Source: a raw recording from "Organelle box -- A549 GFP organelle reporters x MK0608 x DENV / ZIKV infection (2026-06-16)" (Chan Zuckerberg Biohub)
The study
Live human A549 lung adenocarcinoma cells carry one GFP organelle marker and one mCherry virus reporter. They are uninfected or infected with the virus matching the reporter, and given the antiviral MK-0608 (30 uM; blocks viral genome replication) or its solvent DMSO.

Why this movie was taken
It is one of 16 fields of well C2, dengue virus with DMSO; companion wells with this marker are uninfected and/or drug-treated. Nobody chose it for what it shows. Top left: GFP-TOMM20 (mitochondrial outer membrane), a maximum projection that may not span the cells' whole depth. Top right: label-free phase, one plane. Bottom left: mCherry pAL40, a dengue infection sensor; from general knowledge, not the record, such sensors are anchored in the endoplasmic reticulum and move to the nucleus once cut by viral protease. Bottom right: merge, GFP green, mCherry magenta. Spinning-disk confocal, 0.353 µm per pixel. Only 4 frames, at 0, 6, 12 and 18 h after the first; filming began a few hours after virus was added, dose not given. Cells can move, divide or detach unseen between frames. Gamma 0.7, fixed contrast; bright parts can saturate. No bleaching, drift or focus correction. Fields of one well may overlap.

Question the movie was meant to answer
In dengue-exposed cells without antiviral, do the sensor's distribution, the mitochondria and the cells' shape or number change over 18 h, and if so when and in which cells?

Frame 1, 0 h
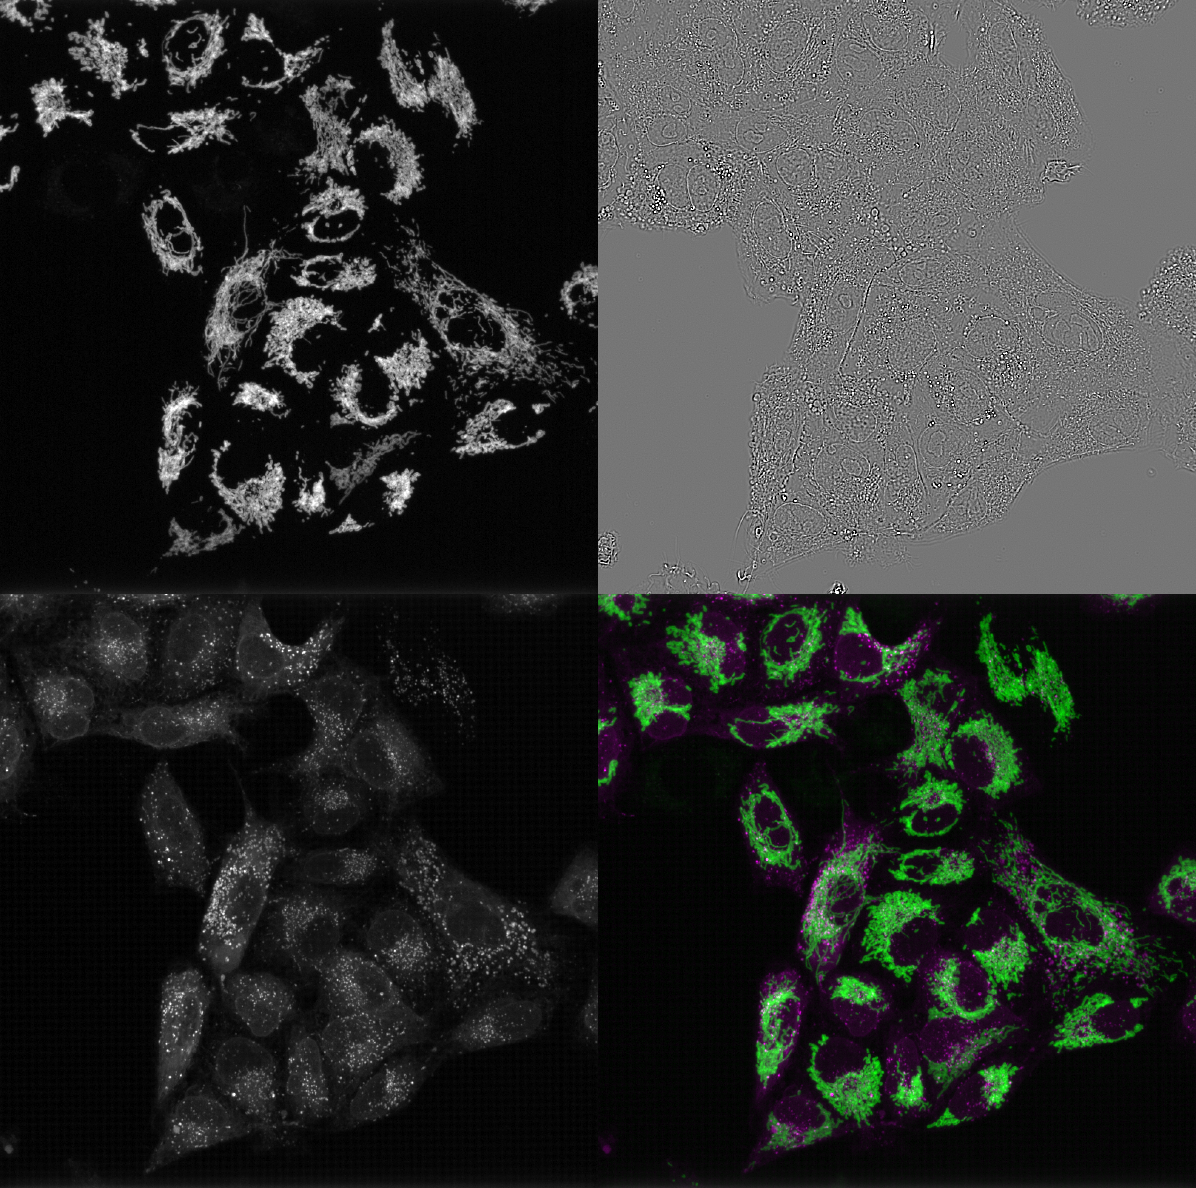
These are A549 lung epithelial cells, spread in a flat island with free edges, and dengue has had only a few hours to enter them. Dengue translates its RNA genome into a polyprotein at the ER, where the viral protease NS2B-NS3 cuts it and replication compartments form. In sensors of this type, the same protease frees mCherry from its ER anchor so that it enters the nucleus. A lasting rise in nuclear over cytoplasmic sensor would therefore report viral protein production, while TOMM20 shows whether mitochondria fragment, elongate or collapse alongside it.

For now, no cell shows convincing sensor activation. The sensor is dim and cytoplasmic, and most nuclei are no brighter than their surroundings. Expression varies: one elongated cell at the island's left edge is brighter throughout, which need not mean infection. Bright puncta probably mark lysosomes holding acid-resistant mCherry or autofluorescent material, since the cell at the upper right edge has them with almost no diffuse sensor. Mitochondria form dense tubular networks, often massed on one side of the nucleus, and run as long threads in the most spread cell. Phase contrast reveals additional flat cells with barely any TOMM20 or sensor signal, whose infection this reporter could miss.

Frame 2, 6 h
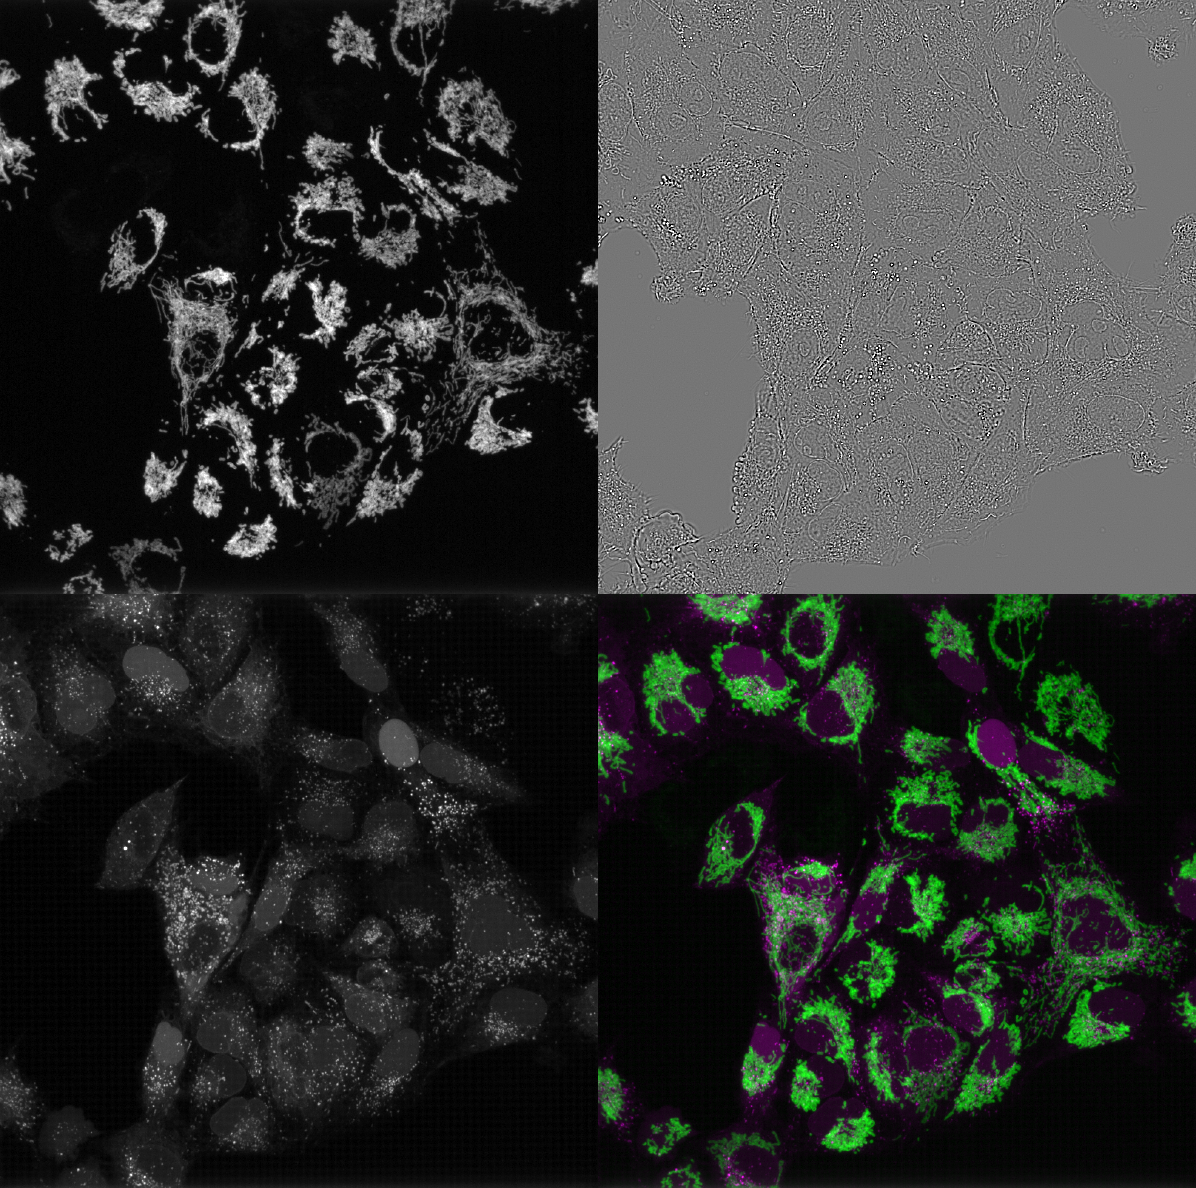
Dengue protease has probably become active in a subset of cells, since the sensor now fills their nuclei. It is clearest in an oval nucleus at the island's upper right, whose cell keeps its mitochondria and bright puncta in a tail on one side, and next in nuclei near the top left and at the lower left edge. The large spread cell, whose nucleus was slightly dimmer than the cytoplasm beside it at 0 h, now has a nucleus about twice as bright. Several others, including some along the lower edge, show a weaker excess. Such a mosaic would fit cells being infected at different times or translating viral RNA at different rates. In U2OS cells with a similar sensor, the shift began about 8 h after dengue infection (PMC9640912). Two uninfected fields have no comparably filled nucleus at this time, but a slight nuclear excess occurs there too, so the weaker rises stay uncertain.

The brightly expressing elongated cell still has a dark nucleus amid abundant cytoplasmic sensor, so high expression alone does not produce the nuclear signal.

Mitochondria remain tubular in sensor-positive cells, and their one-sided massing was already common at 0 h. A few nuclei already show folds or clefts, including those of the spread cell and a cell on the lower edge. The cells have rearranged but stay spread, with no obvious loss, so any viral protein production precedes visible damage here. Movement prevents confident matching of the brightest cell to its earlier self.

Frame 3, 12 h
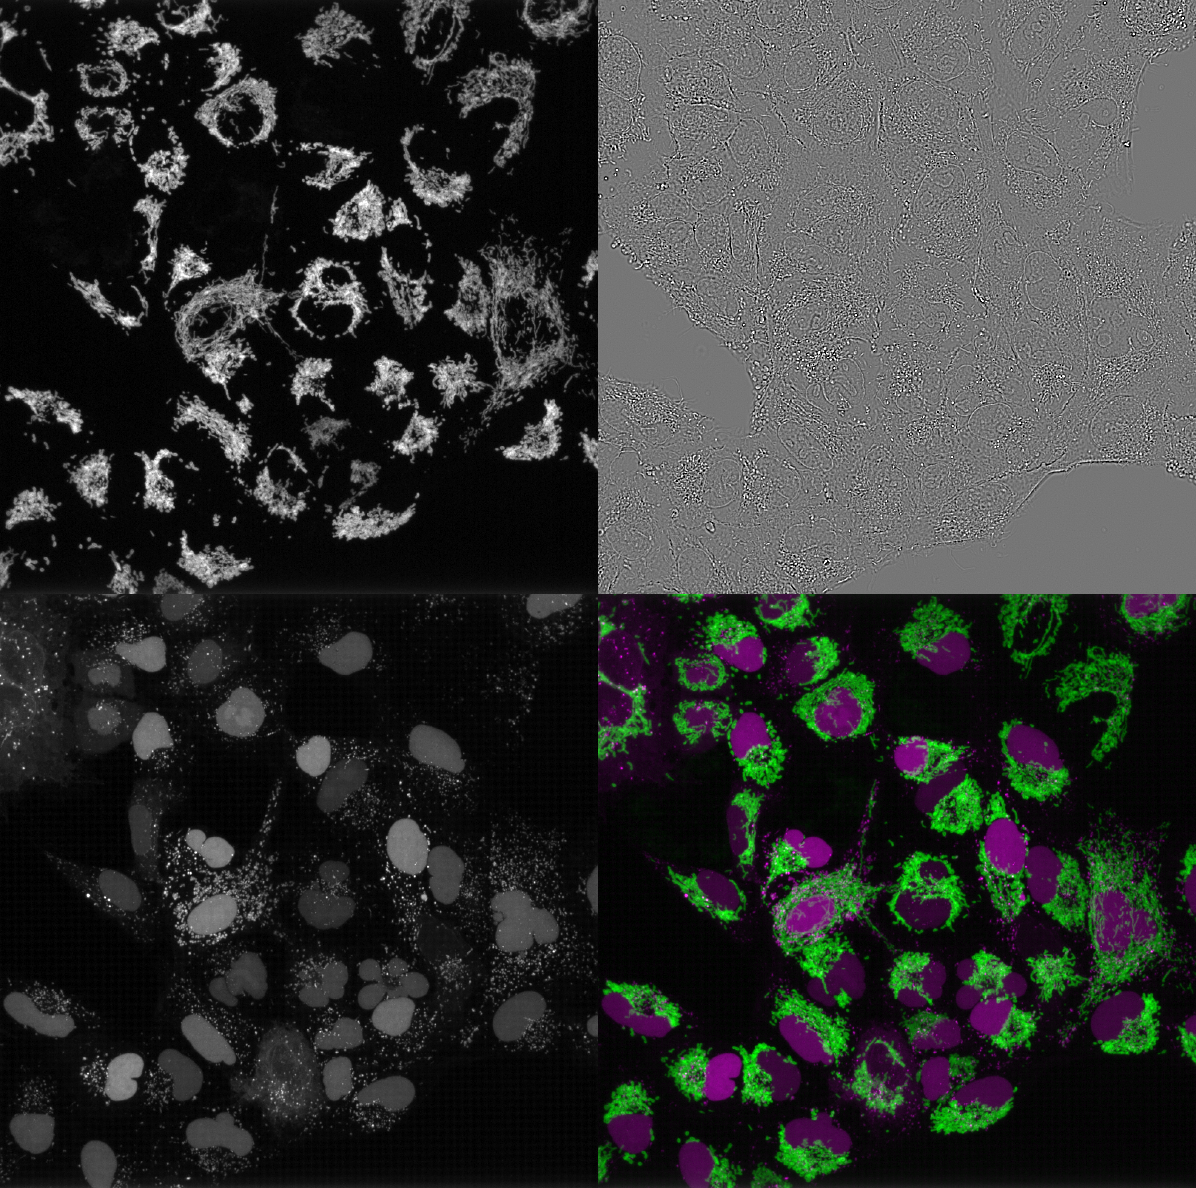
Dengue protease activity has probably spread from a few cells to most of the sensor-expressing cells. The sensor now fills their nuclei, and diffuse signal in the surrounding cytoplasm has fallen to about half its 6 h level, as expected if the ER-anchored pool is being cut and imported. That depletion makes a focus shift a poor explanation, and two uninfected fields keep their sensor in the cytoplasm at this time. Two fields with dengue and MK-0608 have far fewer filled nuclei, so viral genome replication probably speeds the shift. The brightly expressing elongated cell, recognisable by its threadlike mitochondria and puncta, has gone from a dark nucleus to a bright one. The timing still varies: a lower-central cell, one at the upper left edge and a dim cell right of centre keep diffuse cytoplasmic sensor.

Many nuclei are notched or lobed, including that of the large spread cell, and in some the mitochondria crowd into the notch. Filling makes these outlines easier to see, and some are not new: folds or clefts were visible earlier, and uninfected cells also have a few lobed nuclei. In other work, dengue and Zika gather ER-derived replication membranes beside the nucleus (PMC10754076); that these press into nuclei here is only a guess.

Mitochondria remain mostly tubular, though more compact in some cells, and the cells stay spread without obvious loss.

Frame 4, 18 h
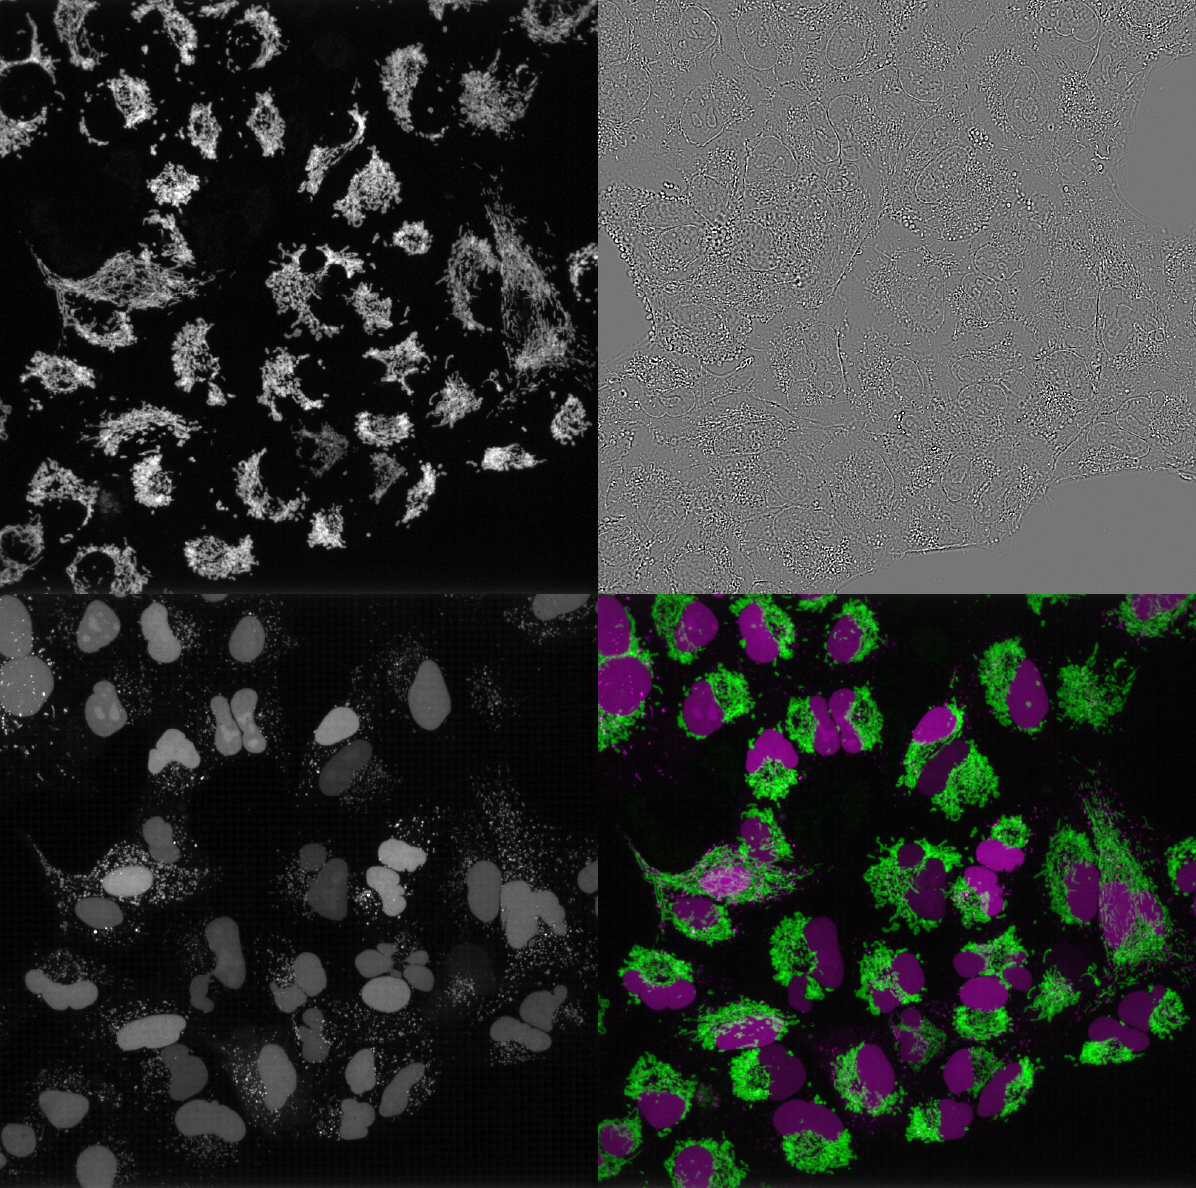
Viral protease has probably now acted in nearly every cell with measurable sensor. The two late cells have caught up: the lower-central one has a filled nucleus with only a faint cytoplasmic haze, and the upper left edge now shows two bright nuclei. A dim cell right of centre stays mostly diffuse, and the upper right cell shows only puncta. Two uninfected fields still hold their sensor in the cytoplasm, which argues against infection-independent release. In two fields with dengue and MK-0608 many nuclei have now filled as well, but later and less completely, so the drug seems to delay the shift rather than abolish it.

Many nuclei are kidney-shaped or lobed. Mitochondria often curve around a pocket on the concave side, which might hold ER-derived replication membranes, the Golgi or both; neither marker labels them. A few uninfected cells have similar nuclei with sensor puncta and mitochondria on one side, so the shape alone does not mark infection.

Cells remain motile, as the elongated cell has moved left by about 30 µm and the left-hand gap has narrowed. Two bright nuclei where one oval nucleus lay, and a back-to-back pair farther up, could be daughters, though no division was captured. Mitochondria stay tubular and no widespread cell loss is evident, so reporter activation precedes any mass death by hours. Two of the brightest 12 h nuclei, beside the elongated cell and at the lower left, have no equally bright counterpart nearby, so single cells may have left, died or dimmed unseen.

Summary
Dengue translates its RNA into a polyprotein at the ER, and its protease cuts this into working proteins. If this sensor works as such sensors do (PMC9640912), the same protease releases mCherry from the ER into the nucleus, so the reporter shows viral protein production, not virus release. At 0 h the A549 cells had dim cytoplasmic sensor without convincing activation. By 6 h it filled a few nuclei, most clearly at the upper right of the island. By 12 h most sensor-expressing cells had bright nuclei and cytoplasm depleted by about half, including the elongated cell whose nucleus was still dark at 6 h. By 18 h the lower-central and upper left edge laggards had followed, leaving a dim cell right of centre mostly diffuse. Many nuclei were notched or lobed by 12 h, a few already at 0 or 6 h, with mitochondria often massed on the concave side. Mitochondria stayed largely tubular, and cells remained spread and motile, so any viral protein production had not yet caused visible collapse.

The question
Largely answered for the sensor. A few nuclei fill by 6 h, most by 12 h and nearly all measurable ones by 18 h, with onset resolved only to 6 h. Two fields of an uninfected DMSO well keep cytoplasmic sensor throughout, so the shift very probably depends on infection. In two fields of a dengue well with MK-0608 it comes later and less completely: few to about a third of nuclei are clearly filled at 12 h and roughly half to three quarters at 18 h. Replication therefore probably speeds it; incoming genomes or incomplete block could explain the rest. Each condition is one well here, so well-to-well variation is untested. Mitochondria show no consistent change in width or fragmentation, and one-sided, compact networks are also common in uninfected cells. Cells stay flat. Lobed nuclei look commoner after activation, but they are harder to see before it and occur in uninfected cells too. Cells or their thin margins cover about 70% of the field at 0 h and 90% at 18 h, much as in uninfected fields, so no infection-specific loss is evident; migration and division cannot be separated, and unseen detachment is possible.

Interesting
First, some nuclei form several rounded lobes or separate bodies: a cluster right of centre and the large spread cell's nucleus keep this form from 12 to 18 h. Replication membranes may indent them, faulty mitosis may have fragmented them, or they may belong to the line's normal variety, since uninfected cells and drug-treated cells before activation show milder examples. The shape is fairly certain, the cause is not. DNA and lamin labels with dsRNA staining, in infected and uninfected cells, would help.

Second, cells may divide after sensor activation. A bright oval nucleus right of centre at 12 h is replaced by two similarly bright ones at 18 h, together holding about a third more area. I am moderately unsure, since migration could explain it; imaging every 10 minutes would settle it.

Third, puncta persist in similar numbers when diffuse sensor leaves the cytoplasm, and the upper right cell has puncta with little diffuse sensor. Uninfected cells have them too, so infection does not create them. They may be a lysosomal pool the protease cannot reach, or autofluorescence. I am fairly confident that they are separate; LysoTracker and sensor-free cells would test it.

